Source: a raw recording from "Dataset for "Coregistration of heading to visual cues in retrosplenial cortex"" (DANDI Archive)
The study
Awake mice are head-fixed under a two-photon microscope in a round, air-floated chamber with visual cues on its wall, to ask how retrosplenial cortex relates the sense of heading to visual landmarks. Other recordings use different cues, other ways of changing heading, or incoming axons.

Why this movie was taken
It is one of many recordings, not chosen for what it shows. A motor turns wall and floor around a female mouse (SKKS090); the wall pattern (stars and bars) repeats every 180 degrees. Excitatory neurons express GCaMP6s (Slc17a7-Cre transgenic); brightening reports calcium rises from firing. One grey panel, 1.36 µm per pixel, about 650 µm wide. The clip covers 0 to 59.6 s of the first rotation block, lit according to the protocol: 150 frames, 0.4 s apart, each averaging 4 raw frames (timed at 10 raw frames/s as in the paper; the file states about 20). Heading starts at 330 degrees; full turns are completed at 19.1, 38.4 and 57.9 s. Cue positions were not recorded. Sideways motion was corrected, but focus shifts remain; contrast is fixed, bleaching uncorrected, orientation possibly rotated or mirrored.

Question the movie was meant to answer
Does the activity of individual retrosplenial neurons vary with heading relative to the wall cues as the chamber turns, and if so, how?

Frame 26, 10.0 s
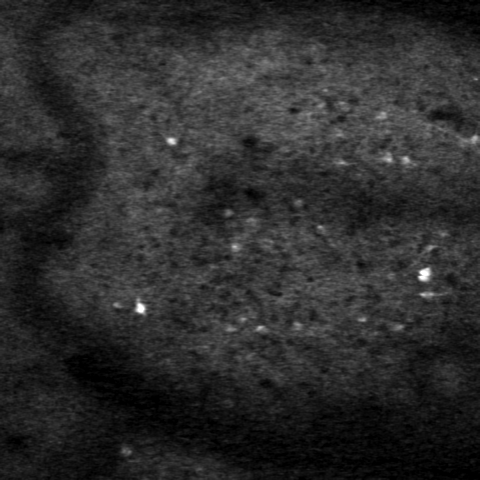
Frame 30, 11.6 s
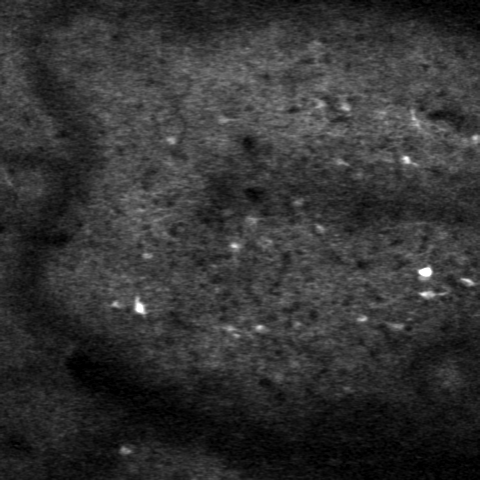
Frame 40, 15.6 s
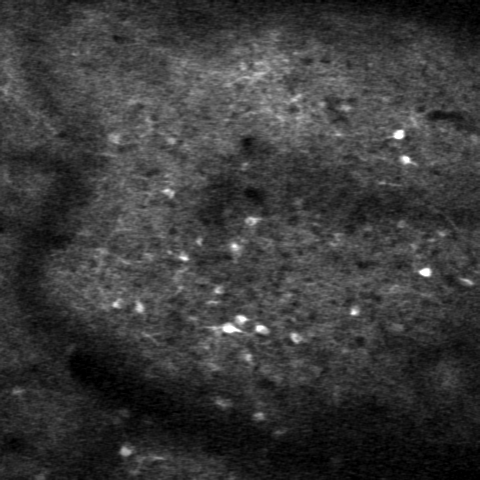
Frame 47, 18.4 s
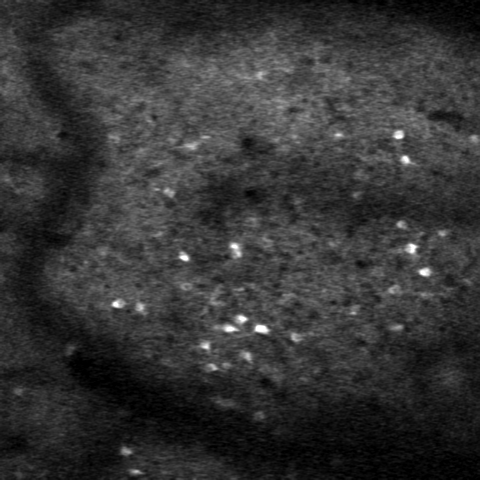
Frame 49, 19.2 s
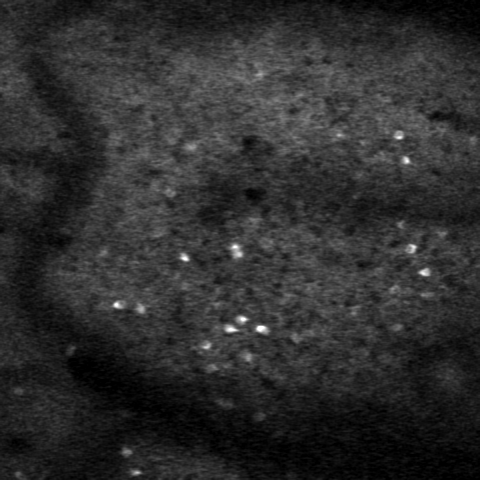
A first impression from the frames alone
Focus shifts fall at about the same point of the turn, just before the best heading candidate lights up. The notes record a clear focus shift from about 27.6 s and a slight one at 46.8 to 47.2 s. Both begin about 155 to 160 degrees into their turn. At 8.4 s, the same point of the first turn, a process beside the right-hand brightest pair and fine upper processes are visible, though no shift was noted then. The upper-right cell with short processes, the best heading candidate, comes on within about 0.5 to 2 s of each time (8.8-9.2, 29.2-29.6, 47.2-47.6 s). Its recurrence may therefore follow a movement, a jolt from the chamber, or a postural or arousal response once per turn, rather than heading itself. A cue that makes the mouse move would be an interesting middle case. The timing is seen; the shared cause is inferred from two shifts and one weak hint.

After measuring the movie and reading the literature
Brief focus shifts, link to chamber angle unproven
The brain slips out of focus once clearly and once faintly at similar points of two of three turns, but other recordings show such slips at many angles, so a link between slips, chamber angle and the one cell is not established and ordinary movement explains them as well.

The test that would settle the cause, aligning axial displacement over many turns with treadmill, video and motor records, could not be run; only 60 s excerpts were available.

In the main movie one focus shift is clear: at 28.4-28.8 s fine structures are exchanged and return by 29.2 s (Z -9.4), without loss of texture contrast, so not simple blur. A second, at 47.2 s, is a single weak frame (Z -3.8) that residual motion within the averaged frames could also produce. At 8.4 s there is none; 60% of the turn-2 change would have been seen there. So the claim holds for 2 of 3 turns, and for 1 of 3 if only a clear shift counts. The process noticed at 8.4 s behaves like a calcium transient.

The candidate cell makes eight sharp rises. Two follow the shifts, and those are the largest (p 0.04). The other six do not, including the rises at 8.8-9.2 and 24.8 s, so a detectable shift is not needed for it to brighten. Its main turn-1 rise, however, starts just after a weak dip at 11.2 s (Z -2.7), and in turn 3 it was brightening before the dip. Its preferred angle is loose: 221, 155 and 157 degrees.

Angle is the open part. In rec_16005654, with the same mouse and cues, nine dips spread round the turn (p 0.27), and none falls after 34 s. Three other recordings have none at 120-165 degrees, and dips do not repeat significantly between turns in any of five movies. Yet in the two same-mouse, same-cue recordings 4 of 6 passages through 120-165 degrees hold a dip. That is p 0.01 for this window, chosen after seeing the main movie, and p 0.16 allowing any window; at Z<-4 it is 2 of 6. At a looser threshold the main movie's own dips cluster (p 0.01). I therefore weakened my first verdict from refuted to not established.

Strong cells do not switch on significantly more often after shifts in any of five movies (p 0.08-0.4), but with two to five events each only a large effect is excluded. Looser counts gave one p of 0.01 (rec_16005619).

The simplest reading remains ordinary, sporadic movement of the brain in an awake mouse, about 68% likely. Axial shifts with locomotion are known (PMC7318612), as is locomotion modulation of retrosplenial neurons (PMC7438634). The source paper corrects sideways movement only and, in the parts read, does not test focus against angle. What moved the brain, and whether the cell follows it, is inferred or untested.

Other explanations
1. Cue- or heading-related movement, startle or arousal in this mouse, not on every turn: about 13%. For: 4 of 6 passages, the main-movie clustering. Against: scattered dips besides; p 0.16 when the window is not preselected.
2. Fixed mechanical jolt or uneven turning of the chamber: about 7%. It should recur each turn; turn 1 has no comparable shift, and rec_16005654 has no Z<-3 dip after 34 s. Motor log unavailable.
3. Cell driven by a non-heading state that also moves the brain: about 8%. Its vector angle is 221, 155 and 157 deg in the three turns, so heading tuning is itself unproven. 6 of its 8 rises do not follow the two shifts (one group follows the weak 11.2 s dip).
4. Cell signal made by the change of focus: about 4%. It stays bright for seconds after focus returns, but dips to 26 at 28.8 s, so its turn-2 onset may be masked or sharpened.

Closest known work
PMC7318612 (opened, passages), nearest: axial shifts of several microns during locomotion in awake two-photon imaging change apparent signals; somata less affected than boutons. Same: focus shifts of the movement kind. Differs: V1 synapses, reference volume and treadmill record, no rotating chamber. Left as new: only an unproven angle preference in one mouse.
PMC7438634 (opened, passages): locomotion modulation of retrosplenial neurons, stronger than V1; no focus analysis by heading in the passages read.
PMC10082791 (opened, parts): heading cells in this preparation; no focus analysis found.
Two searches on this gave nothing closer.

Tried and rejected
Frame difference, sharpness and unfiltered background correlation were dominated by an electronic ripple. Blending injection averaged noise down; replaced by additive injection. Loose onset counts over all ROIs were noise-heavy, with p 0.01 after shifts in rec_16005619, 0.08 around them in rec_16005654, 0.09 before them in the main movie, others 0.15 or more. Strong cells only: post-shift p 0.4, 0.3, 0.3, 0.2, 0.08 in five movies with 2-5 events each; single large responses exist (13 cells in rec_16005636, 10 in rec_16005619). One of 96 strong cells rises after both main-movie shifts (p 0.12); that cell was not matched to the named one. The first event list for other movies omitted the opening frame of rec_16005619 (269 deg, Z -9.3); a check includes it.
Processing: rigid shifts were removed and 4 raw frames averaged, so sideways movement within a frame could make a dip by blur. Contrast falls at 35.2 s in rec_16005636 (0.87), 38.8 and 50.4 s in rec_16005659 (0.94, 0.93) and 18.4 s in rec_16005654 (0.92), so part of those could be blur; not at 28.8 s in the main movie. The one-frame 47.2 s dip could be residual motion. The 60 s excerpt leaves only three turns. Head-rotation movie not used: its focus varies with angle by design.

